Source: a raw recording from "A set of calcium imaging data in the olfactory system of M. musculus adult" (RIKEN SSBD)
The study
In vivo two-photon GCaMP imaging at several stages of the adult mouse olfactory system (sensory neuron cell bodies, their axon terminals in olfactory bulb glomeruli, mitral/tufted cells), comparing activity during nasal airflow and during odors.

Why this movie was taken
It is one of a series of repeated trials at different airflow rates (50, 100, 200 and 300 among those listed, probably mL/min). This is rate 100, field posterior2, trial 2, showing olfactory sensory neuron axon terminals in glomeruli. The GCaMP variant is not recorded. Both panels show the same 509 x 509 µm field, 1.99 µm per pixel. Left: fluorescence in gray, lightly smoothed. Right: dF/F against the mean of 0-9 s, 4 µm blur; black no change, red +12%, yellow +32%, white +60% or more, blue -10%, cyan -20%. 104 frames, 0.429 s apart, as a 3-frame running mean, from 0.0 to 44.2 s. Airflow times are not recorded; onset near 13 s is only inferred from other sampled trials, and the end is unknown. There is no motion or bleaching correction, and detector offset is not subtracted. Sniffs cannot be resolved; fast flicker or banding may be aliasing. The trial was not selected for its content and may be uneventful.

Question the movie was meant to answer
Does fluorescence in the sensory axon terminals change during nasal airflow at this rate and, if so, where and when?

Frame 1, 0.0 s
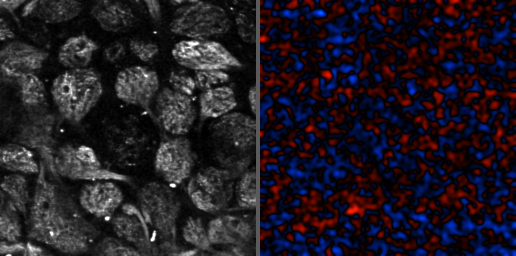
Olfactory sensory neurons send their axons from the nose to the bulb, where they end in glomeruli: here, two to three dozen rounded or elongated islands of GCaMP-labelled neuropil. The dark gaps between them probably hold unlabelled juxtaglomerular cells and vessels, and the tapering strands leading into some islands are probably axon bundles.

From other work, each glomerulus collects axons from neurons expressing one odorant receptor, so each island reports one receptor channel. Spikes open presynaptic calcium channels, and the calcium drives glutamate release onto mitral, tufted and periglomerular cells, while GABA and dopamine from local interneurons restrain that entry. GCaMP therefore reports terminal calcium, close to the bulb's input. Many sensory neurons also respond to airflow pressure, apparently through the same cAMP cascade that odors use, and the trial asks which channels flow at rate 100 recruits.

At this moment, within the baseline period, the terminals appear to be at rest. Brightness differs between glomeruli, but that mixes GCaMP expression, axon density and depth with resting calcium. The dF/F map is mostly fine speckle that ignores glomerular borders, as expected from noise. A weakly raised patch in the lower-central field, over and beside glomeruli there, could be slight spontaneous or breathing-linked activity, but one frame cannot separate that from noise or drift.

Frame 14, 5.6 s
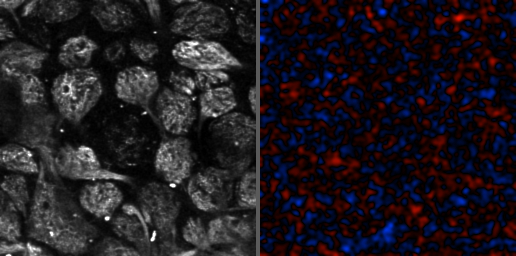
The sensory axon terminals stay at rest through this stretch of baseline: no glomerulus shows a calcium rise that fills its outline and lasts. The weakly raised lower-central patch noted at 0.0 s has faded by about 2 s, and similar faint patches come and go elsewhere, so it no longer stands out as a candidate response.

The whole field does drift slightly, a little below its mean near 2.6 s and a little above it near 4.7 s, by less than 1% on average. Because these shifts spread across several glomeruli and the gaps between them, they do not look like recruitment of particular receptor channels. Small brain movement, blood-volume changes or aliased breathing could each produce them, and weak shared breathing-driven input cannot be excluded.

Any spontaneous or sniff-driven firing is therefore too weak, or too averaged out, to emerge here. That leaves a quiet reference for judging a later airflow response: fine speckle mostly stays within 5%, and a whole glomerulus averages within about 1-2% of its mean.

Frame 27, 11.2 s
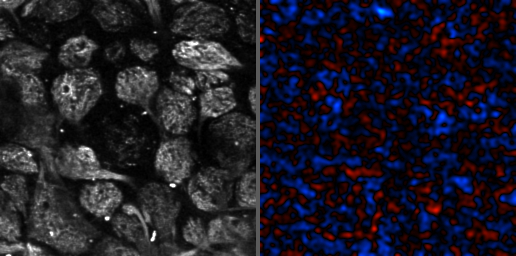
The sensory axon terminals remain at rest: no glomerulus gains a calcium rise that fills its outline and persists, so there is still no sign of airflow-driven input. That fits an onset near 13 s, though the inferred time is not proof.

One small spot near the margin of a glomerulus at the top of the field brightens by up to 30% at about 7 s, then sits below its mean from 9.4 to 11.2 s. It covers far less than the glomerulus, whereas airflow acting on neurons sharing a receptor would be expected to raise calcium across much of their shared neuropil. A slight tissue or focus shift across a fluorescent edge is the likelier cause, although a brief local terminal event cannot be excluded.

By 10.3-11.2 s, weak dips become somewhat more common, crossing parts of glomeruli and the gaps between them. They lower most glomerular averages by only about 1-3%, so drift, bleaching, a blood-volume change or a lull in weak breathing-linked firing could produce them, and they are poor evidence for suppressed terminal calcium.

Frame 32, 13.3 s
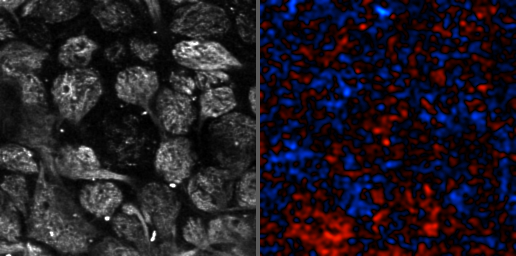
The first plausible airflow response begins here: calcium starts to rise in the axon terminals of a large, tapering glomerulus near the lower-left corner, in the dim lower-central glomerulus and in one at the bottom margin. None shows a coherent gain through 12.9 s, then at 13.3 s each lies about 4% higher than one frame earlier, with about 5% across the lower part of the tapering glomerulus. Most of the round glomerulus between the first two stays slightly below its mean, which argues against a whole-field shift.

The timing fits the inferred onset near 13 s. Probably, sensory neurons sharing one receptor have begun firing to airflow, and their spikes are opening presynaptic calcium channels. A patchier rise over the very dim central glomerulus is only a candidate, since low resting fluorescence inflates noise in dF/F.

Most other glomeruli remain near baseline, so any recruitment is so far selective. Averaging over three frames can spread a later, abrupt start back into this frame, so this small rise dates the onset only to within a frame or so; persistence will be the test.

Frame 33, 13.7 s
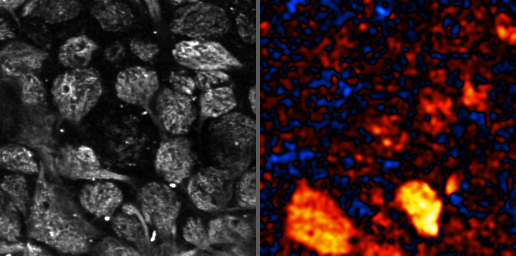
Airflow input, if the inferred onset is right, has now recruited at least two receptor channels strongly. Calcium fills the axon terminals of the large tapering glomerulus, at nearly 20% above baseline. It also fills the dim lower-central glomerulus, which jumps to about 35% and overtakes it. Both rises stop at glomerular borders, while the round glomerulus between them stays near baseline. This confirms the response suspected at 13.3 s and makes movement or a blood-volume change unlikely.

Probably, many sensory neurons converging on each glomerulus began firing nearly together, opening presynaptic calcium channels throughout the neuropil. The three-frame mean blurs the true speed, and dF/F size does not rank input, because resting fluorescence and sensor level differ.

A small patch at the margin of a lower-right glomerulus is already above 20%, so it is probably a sliver of a separate active glomerulus or axon bundle. Weaker gains of about 8-12% appear in two adjoining right-central glomeruli, at the upper-right edge and at the bottom margin, and a patchier one of about 5% in the very dim central glomerulus. Most others remain quiet, so recruitment is selective.

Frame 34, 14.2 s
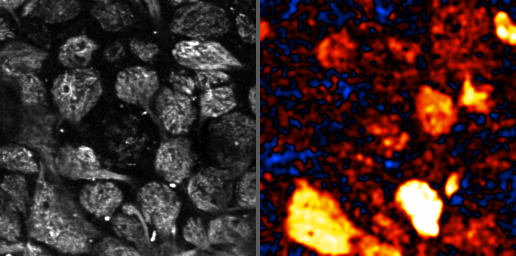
The airflow response is strengthening in the terminals already recruited and emerging in more receptor channels. Terminal calcium in the responding lower-central glomerulus climbs past 60% above baseline, where the map saturates, and its resting-dim neuropil now visibly brightens. The large tapering glomerulus reaches about 37%, and the small patch beside the lower-right glomerulus doubles to about 45%. The two right-central candidates are now convincing at about 20%, as are terminals at the upper-right edge and in a glomerulus at the bottom margin, at about 25-35%.

Weaker rises of roughly 5-10% appear in a round upper-left glomerulus, a small one near the top and parts of the large upper-right one. Their later appearance may reflect weaker or slower sensory drive, or simply later emergence from noise; frame averaging also stretches any abrupt rise. The very dim central glomerulus stays patchy and barely gains, so it remains uncertain.

The round glomerulus between the two strongest responders stays near baseline, so input remains selective, probably because receptor channels differ in airflow sensitivity.

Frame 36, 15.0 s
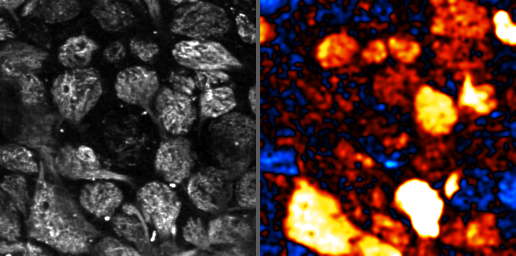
Airflow input is still building in most channels and reaching more of them, but the earliest large responder has already peaked. Terminals of the tapering glomerulus reach about 48% at 14.6 s and stop gaining by 15.0 s. The lower-central responder keeps loading beyond the map's ceiling: the raw fluorescence puts it near 130%, up from about 75% at 14.2 s. The upper-right edge terminals double, the bottom-margin glomerulus climbs from about 25% to 40%, and the larger right-central one from about 20% to 35%, mainly by 14.6 s. Calcium entry still exceeds clearance in these.

Three upper glomeruli, including a small one barely raised at 14.2 s, now fill their outlines at roughly 15-20%, and the large upper-right one follows at about 14%. These later responses may reflect weaker or slower sensory drive, stretched by averaging and indicator kinetics. The very dim central glomerulus has lost most of its signal, so its brief rise of about 6% did not last.

Dips of about 7-10% now follow glomeruli at the left edge, the upper-left corner and the right edge. Reduced resting firing or interneuron inhibition of terminals could lower calcium there. The gaps between glomeruli do not fall, which argues against bleaching or a field-wide blood-volume change.

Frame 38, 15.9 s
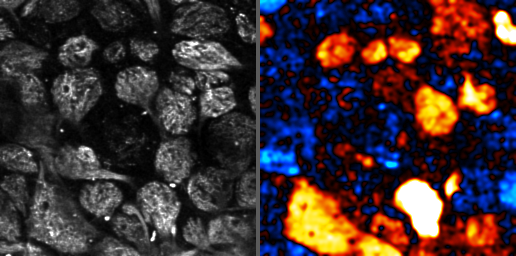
Terminal calcium has stopped building in the strongest channels and is falling in several, while slower channels still load. The tapering glomerulus falls from about 47% to 32%, both right-central glomeruli from about 36-39% to 28-30%, and the upper-right edge terminals also ease. The lower-central responder saturates the map, but its raw fluorescence tops out near 130% at about 15.5 s and then begins to slip. The two smaller upper glomeruli instead climb from about 20% to 25-28%, so these channels peak later.

Sensory adaptation, presynaptic inhibition or calcium clearance catching up with entry could explain the easing. Tissue between glomeruli falls by only 1-2%, so a field-wide shift contributes little.

The left-edge glomerulus sinks further, to about -13% within its own outline, and the right-edge and upper-left corner glomeruli to about -15%. Such border-following dips, in the same glomeruli in other trials of this field, make lowered terminal calcium the likelier reading, from less resting firing or presynaptic inhibition. Adjacent small rises and dips beside the central axon strand suggest slight tissue displacement instead.

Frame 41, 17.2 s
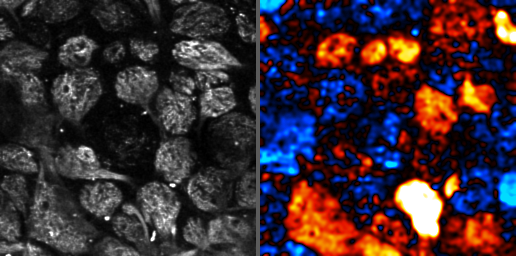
Calcium is now falling at different rates in different receptor channels, so entry into the terminals no longer matches clearance in most of them. The tapering glomerulus halves, from about 32% to 16% above baseline, and the larger right-central glomerulus drops from about 28% to 18%. The upper-right edge terminals lose about a third of their rise. The lower-central responder still saturates the map, but its raw fluorescence declines too, from about 125% to 100%. Of the two smaller upper glomeruli, one holds near 25% while its neighbour still climbs to about 34%.

The gaps between glomeruli change by less than 1%, so a field-wide shift cannot explain this loss. Sensory adaptation or presynaptic inhibition probably reduces calcium entry during continued airflow, though weaker airflow cannot be excluded.

The left-edge glomerulus holds near -13% without deepening, while a milder dip of about 9% now fills a sharply bounded dim area above it, which may be a deeper glomerulus. The right-edge glomerulus passes -20%. Local focus drift or blood-volume change remains an alternative to suppressed terminals.

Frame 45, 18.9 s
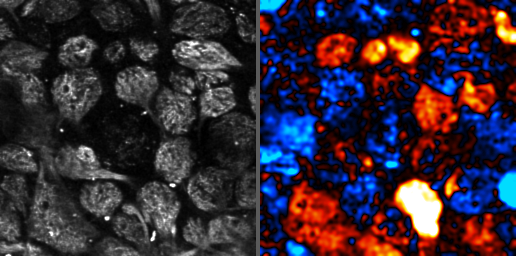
Terminal calcium keeps easing in most responding channels, while several other glomeruli sink below baseline. The tapering glomerulus falls from about 16% to 11%, the right-central glomeruli to about 12%, and the upper-right edge terminals weaken. The lower-central responder still saturates the map, but its raw fluorescence slips from about 100% to 80%. The two smaller upper glomeruli hold near their maxima, at about 27% and 33%. Calcium entry is therefore probably declining at channel-specific rates, with drive still substantial in some.

The round glomerulus between the two strongest responders, nearly flat until now, dips to about -5% across its outline, as do a large upper-left-central one and the dim right-edge one. The small right-edge glomerulus below goes to about -25%, beyond the map's floor of -20%. This match to glomerular borders strengthens the case for reduced terminal calcium. Less resting firing in the nose is one candidate; presynaptic inhibition by GABA and dopamine, whose interneurons link many glomeruli (PMC7304284), is another. Uniform bleaching fits poorly, because the glomerulus below the larger right-central one stays slightly above baseline and the gaps barely change.

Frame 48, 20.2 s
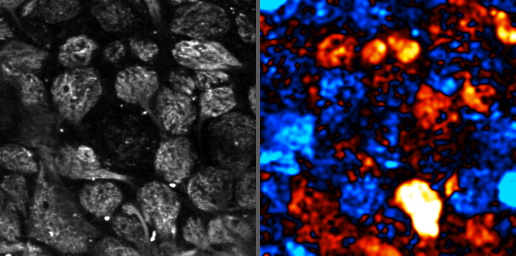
Terminal calcium keeps draining across the responding channels, weak and strong alike. The tapering glomerulus halves again, from about 11% to 5%, and no longer fills evenly; the larger right-central glomerulus thins to about 9%, and the large upper-right one breaks into patches close to noise. The two smaller upper glomeruli now start to decline, to about 21% and 29%, and the lower-central responder slips to about 75% in raw fluorescence although the map still shows it saturated. Continuing drive probably still supports calcium entry in these larger responders, while adaptation or presynaptic inhibition reduces it throughout.

The round glomerulus between the two strongest responders now dips more evenly, near -8%, and the left-edge glomerulus and the dim area above it lie near -15%. The small right-edge glomerulus stays beyond the map's floor. The glomerulus below the larger right-central one has lost its slight gain, so a shared decline of about 1% from bleaching or drift is plausible. That is far smaller than these dips, which still favour lowered terminal calcium, with local focus shift or blood volume as weaker alternatives.

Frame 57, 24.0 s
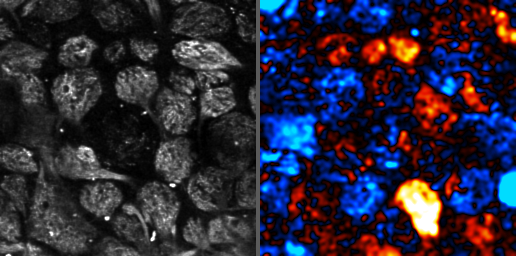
The strongest channel, which has been easing since about 15.5 s, now loses calcium faster. The lower-central responder's raw fluorescence declines only from about 76% to 68% by 22.8 s, then to about 57% at 24.0 s, and half of its area leaves the map's saturated range. A slow loss giving way to a faster one suggests that drive is dropping, rather than adaptation simply continuing.

Most responders follow the same pattern after a small shared pause. The tapering glomerulus holds at about 6% until 22.8 s and falls to 2%; the right-central glomeruli hold near 11% and drop to 6-8% by 24.0 s; the round upper-left one halves over the interval. Non-responders swing with them by 1-2%, the round glomerulus between the strongest responders dipping less near 22.8 s and more at 24.0 s, so part of this is probably shared drift or breathing-linked input.

The two smaller upper glomeruli remain clearly raised, near 14% and 27%. The suppressed left-edge glomerulus recovers slightly, from about -14% to -11%. This could be the start of the end of airflow, but the turn is too small to be sure yet.

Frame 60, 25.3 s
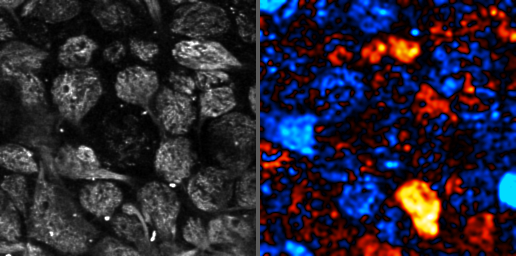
Responding and suppressed channels now turn together, which makes this the likeliest end of airflow. The lower-central responder drops from about 57% to 36%, its steepest loss so far, and leaves saturation almost entirely by 24.9 s. The upper-right edge terminals halve, the smaller right-central glomerulus falls to baseline and its larger neighbour to about 5%. At the same time the left-edge glomerulus climbs from about -11% to +3%, a lower-right glomerulus recovers most of its dip, and the right-edge one rises from about -30% to -24%.

Opposite movements in different glomeruli, with the gaps between them steady, cannot come from shared drift. Probably sensory drive stopped, so clearance outpaces calcium entry in driven terminals while suppressed ones are released. In other trials of this field, at this and other flow rates, the same glomeruli turn at nearly the same time, as expected from a scheduled offset, although airflow times are not recorded.

The left-edge rise is uneven but lifts the glomerulus as a whole, so renewed terminal activity is likelier than slight displacement. The two smaller upper glomeruli remain near 14% and 25%, so their calcium clears slowly or some drive persists.

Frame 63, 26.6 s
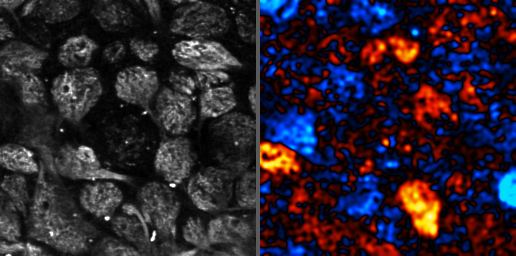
A new receptor channel is switching on while the earlier responders decline: calcium climbs in the axon terminals of the left-edge glomerulus, the one that sat below baseline during the response. Its neuropil averages about 3% at 25.3 s and 22% at 26.6 s, filling most of its outline and stopping sharply at the still-depressed dim area above. The rise also appears at this time in other trials of this field, so it is probably locked to the stimulus, and a chance focus shift is unlikely.

If airflow has just ended, this could be rebound firing or release from presynaptic inhibition, either of which fits the earlier dip being true suppression. A delayed airflow response is possible too. Other dipped glomeruli recover at the same time, most clearly a wedge above the larger right-central one, from about -13% to -5%, and one in the lower-left corner.

Meanwhile, the lower-central responder falls from about 36% to 26%, the two smaller upper glomeruli weaken, and the patch beside the lower-right glomerulus fades to near noise. The larger right-central glomerulus steadies near 6%. Driven terminals are clearing calcium as suppressed ones regain it.

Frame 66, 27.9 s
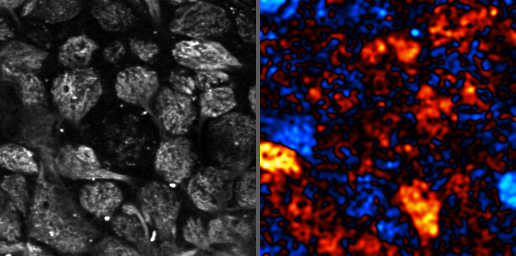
The late-recruited channel keeps loading calcium and then nears a plateau. Terminals of the left-edge glomerulus climb from about 22% to 31% above baseline, with the brightest parts above 40%, and slow by 27.9 s. The rise still fills the outline and has now lasted several frames, so sustained calcium entry is probable. Rebound firing, release from presynaptic inhibition or a delayed response all still fit.

The earlier responders drain: the lower-central one falls from about 26% to 19%, and the taller of the two smaller upper signals from about 20% to 17%. The larger right-central glomerulus instead holds near 8%.

Meanwhile, suppression lifts widely. Dips shrink from about -6% to -4% in the round non-responder and from -12% to -9% in the dim left area, the large upper-left-central glomerulus returns to baseline, and the small right-edge one rises from about -21% to -16%. The large upper-right glomerulus gains about 3% and the tapering one 1%. The gaps between glomeruli stay flat, so a shared upward drift explains little of this; resting terminal calcium is probably recovering after the drive or inhibition that lowered it has ended.

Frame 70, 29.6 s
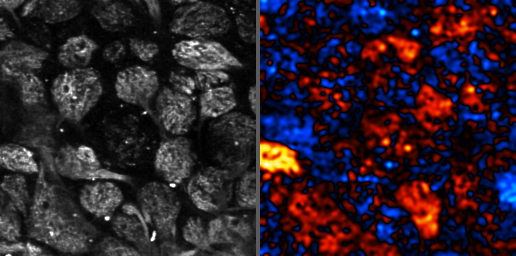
The late-recruited channel has stopped loading but holds its calcium: terminals of the left-edge glomerulus stay near 32% above baseline, so entry probably now balances clearance. A plateau lasting about 2 s suggests continued firing rather than one brief rebound burst, though slow clearance remains possible.

The lower-central responder keeps draining, from about 19% to 12%, and has lost about two-thirds of its signal in the last 4 s. That gives a scale for how fast these terminals and the indicator can clear once drive drops. The two smaller upper glomeruli ease by about 3%. The tapering glomerulus gains only about 1%, to 5%, so renewed input there is possible but very weak.

Recovery continues in the suppressed channels: the small right-edge glomerulus rises to about -12%, the dim left area to about -6%, and the round non-responder reaches baseline. Driven channels falling and suppressed ones rising toward their resting level is what an ended stimulus would produce, with the left-edge glomerulus as the clear exception.

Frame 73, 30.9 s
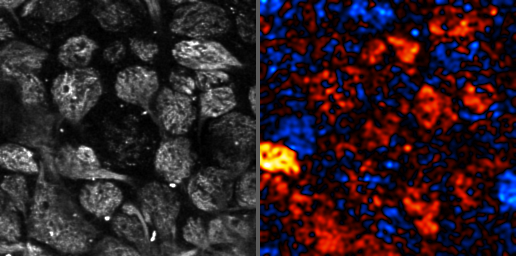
The late-recruited channel keeps its terminals loaded while the strongest early responder continues to clear. Terminals of the left-edge glomerulus hold near 31% above baseline, with only a small lower spot reaching the saturated range, so the plateau now exceeds 3 s. That favours sustained firing over a brief rebound burst, although slow clearance could still contribute.

The lower-central responder slips smoothly from about 12% to 8% and turns patchy. Both right-central glomeruli hold near 8%, the smaller one after a gain of about 4%, and the tapering glomerulus keeps a rise of about 6%. These small residues are above the baseline fluctuations, so weak input may persist or have resumed there, but they are too small to separate from local drift.

The small right-edge glomerulus recovers further, from about -12% to -10%, and the dim left area nears -5%. The suppressed channels are therefore still returning toward rest, several seconds after the shared turn near 24-25 s.

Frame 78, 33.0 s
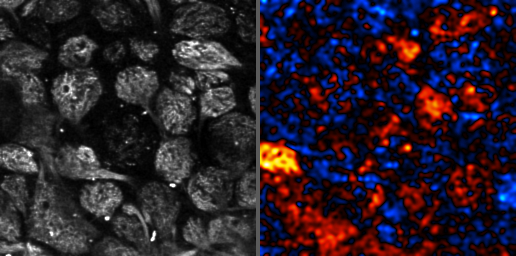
The late channel begins to lose terminal calcium while the strongest early responder finishes clearing. The left-edge glomerulus holds near 32% until 31.8 s, then eases to about 27% by 33.0 s, ending a plateau of roughly 4 s. Calcium entry there has probably started to wane, though the loss is still slow.

The lower-central signal falls from about 8% to 3% and fragments to near noise, so clearance has nearly restored its baseline level. Weaker residues change little: the larger right-central glomerulus stays near 8% and the tapering one near 6%, somewhat more in its lower part, so there is no convincing renewed drive.

The dip in the dim area above the left-edge glomerulus largely fades, to about -2%, while the small right-edge one stays near -8%. Of the two smaller upper glomeruli, one stays near 15% while its smaller neighbour fades to about 3%, so even adjacent channels clear at different rates. Adjacent gains and losses beside the curved axon bundle suggest slight displacement rather than terminal activity.

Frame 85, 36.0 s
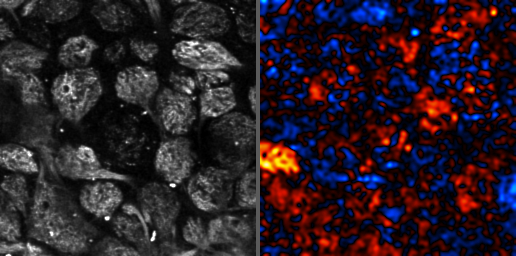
The late channel keeps losing calcium slowly, and the last early responders fade. Terminals of the left-edge glomerulus fall from about 27% to 22% above baseline while still filling their outline. The lower-central responder lost most of its signal within about 5 s of its fast decline, so this slower loss probably reflects continued, waning firing, unless clearance differs between the two channels.

The larger right-central glomerulus eases from about 9% to 7%, the tapering glomerulus from about 6% to 3%, and the remaining raised upper glomerulus from about 15% to 9%. Any residual sensory drive in these channels is therefore weak and declining, or partly a slow focus fluctuation.

The small glomerulus just below the left-edge one gains about 2%, to 6%, perhaps through weak late input or local drift. The small right-edge glomerulus dips again to about -11% at 33.9 s and returns to -8%, and a dim one at the top stays near -6%, so recovery from suppression is incomplete and uneven.

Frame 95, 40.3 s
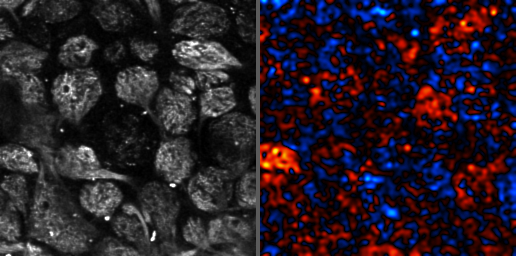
The late-recruited channel goes on losing terminal calcium. The left-edge glomerulus falls gradually from about 22% to 14% above baseline, still filling most of its outline, without a hold and a sudden drop. Firing is probably waning more than 10 s after this channel switched on, and the slow course argues against one brief burst. Surrounding tissue does not change in step, so a reversing focus shift is unlikely.

The larger right-central glomerulus fluctuates around 4-7%, lowest near 37.3 s and higher again from 39.1 s, and the bottom-margin glomerulus rises from about 5% to 11% near 39.5 s. Slow, weak fluctuations in sensory drive are plausible, although drift of a few percent could contribute. The remaining raised upper glomerulus briefly regains about 12%, then fades to about 7%.

The small right-edge glomerulus recovers from about -8% to -5%, and most other formerly dipped glomeruli lie within a few percent of baseline. Most of the population has therefore returned to rest, leaving weak signal in a few channels.

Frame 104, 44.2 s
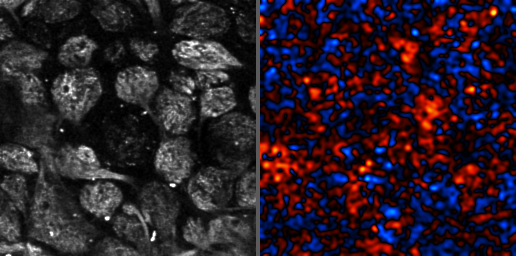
The recording ends with calcium mostly cleared from the late channel and weak signal left in a few others. Terminals of the left-edge glomerulus fall from about 14% to 8% above baseline and become patchy, so firing there has probably waned and clearance is outpacing entry. The larger right-central glomerulus dips to its core near 42.9 s, then returns to about 7%, and the raised upper one stays near 10%, so weak drive or slow drift persists in both. The round lower-right glomerulus stays only about 3-4% above baseline, too little to call a response, and the small right-edge one remains near -5%.

Overall, calcium in selected channels rose from about 13.3 s, peaked at different times and decayed unevenly while other glomeruli were suppressed. Near 24-25 s the responders fell faster, the suppressed glomeruli began to recover, and one of them overshot into a slow late rise. That supports selective recruitment and suppression by airflow lasting about 11 s. Airflow times are not recorded, so the offset remains inferred, and the cause of the late response is not settled.

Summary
Olfactory sensory neurons send axons into glomeruli, and other work shows that each glomerulus normally pools one receptor type. Spikes let calcium into the terminals, where GCaMP reports it. Until 12.9 s, no glomerulus showed a lasting, glomerulus-wide rise. From 13.3 s, calcium rose in the large tapering and lower-central glomeruli, then by 13.7-15.0 s in the right-central, upper-right edge, bottom-margin and several upper ones, while many neighbours did not respond. The tapering glomerulus peaked at 14.6 s near 48%, the lower-central one at about 15.5 s near 130% (estimated from raw fluorescence, since the map saturates at 60%), and two small upper ones only at about 17-19 s. Most then eased during the response, probably through adaptation or presynaptic inhibition. Other glomeruli sank below baseline, most deeply at the right edge, to about -30%. Near 24-25 s the system turned: responders fell faster, suppressed glomeruli began to recover, and the left-edge glomerulus swung from about -14% to +32% by about 28 s, held for roughly 4 s and declined slowly from about 32 s. By 44.2 s most of the field was near baseline, with weak residual signal in a few glomeruli, so lasting bleaching was probably small.

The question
Yes, with one inference. Terminal fluorescence clearly changes: the quiet baseline to 12.9 s gives way at 13.3-14.2 s to rises that fill particular glomeruli and stop at their borders, from roughly 5% to over 100%, and from 15 s to border-following dips elsewhere. The gaps between glomeruli stay within a few percent. Airflow times are not recorded, but the onset near 13.5 s and the shared turn near 24-25 s recur in the three other trials at this rate, in the same glomeruli, so both are probably locked to an airflow of about 11 s. One trial each at rates 50 and 200 shows a similar map and timing, so the pattern is not specific to this rate; at 200 the upper glomeruli stayed raised more strongly until about 24 s. With single trials at those rates, graded dependence on flow is only suggested. The movie cannot separate mechanical from odor-driven input.

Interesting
1. The left-edge glomerulus was suppressed during the response, then rose as responders fell (half-way at 25.8 s). It did so in all six trials examined, so a chance focus shift is unlikely, though tissue movement locked to the stimulus is not excluded; sideways movement was below about 1 µm. The rise fell e-fold in about 10 s, against about 3.5 s for the lower-central responder after 24 s, which suggests continued firing. Rebound firing, release from inhibition or a delayed response could cause it. Vary airflow duration with logged timing and a calcium-independent reference dye.

2. Several glomeruli dipped during the response and recovered from about 24-25 s, most clearly the small right-edge one, which was near -5% by 44.2 s. The same glomeruli dipped in the other trials. Confidence that the dips follow the stimulus is high; confidence in the cause is low to moderate. Resting firing may have dropped in the nose, or GABA and dopamine from interneurons may have reduced calcium entry; dopamine neurons that co-release GABA do link many glomeruli and inhibit sensory terminals through D2 receptors (PMC7304284). Image the same receptors' cell bodies in the nose, and repeat with GABA-B and D2 receptor blockers and the reference dye.

3. Responders differed in time course: the tapering glomerulus lost two-thirds of its rise by 17.2 s, the lower-central one kept more than half of its peak at 20 s, and the two small upper ones peaked 3-4 s later than the tapering one. Receptor channels may differ in how fast they are driven and adapt. The difference is fairly certain, its cause less so, because indicator level and clearance may differ. Compare unsaturated traces with cell-body recordings of the same receptors.

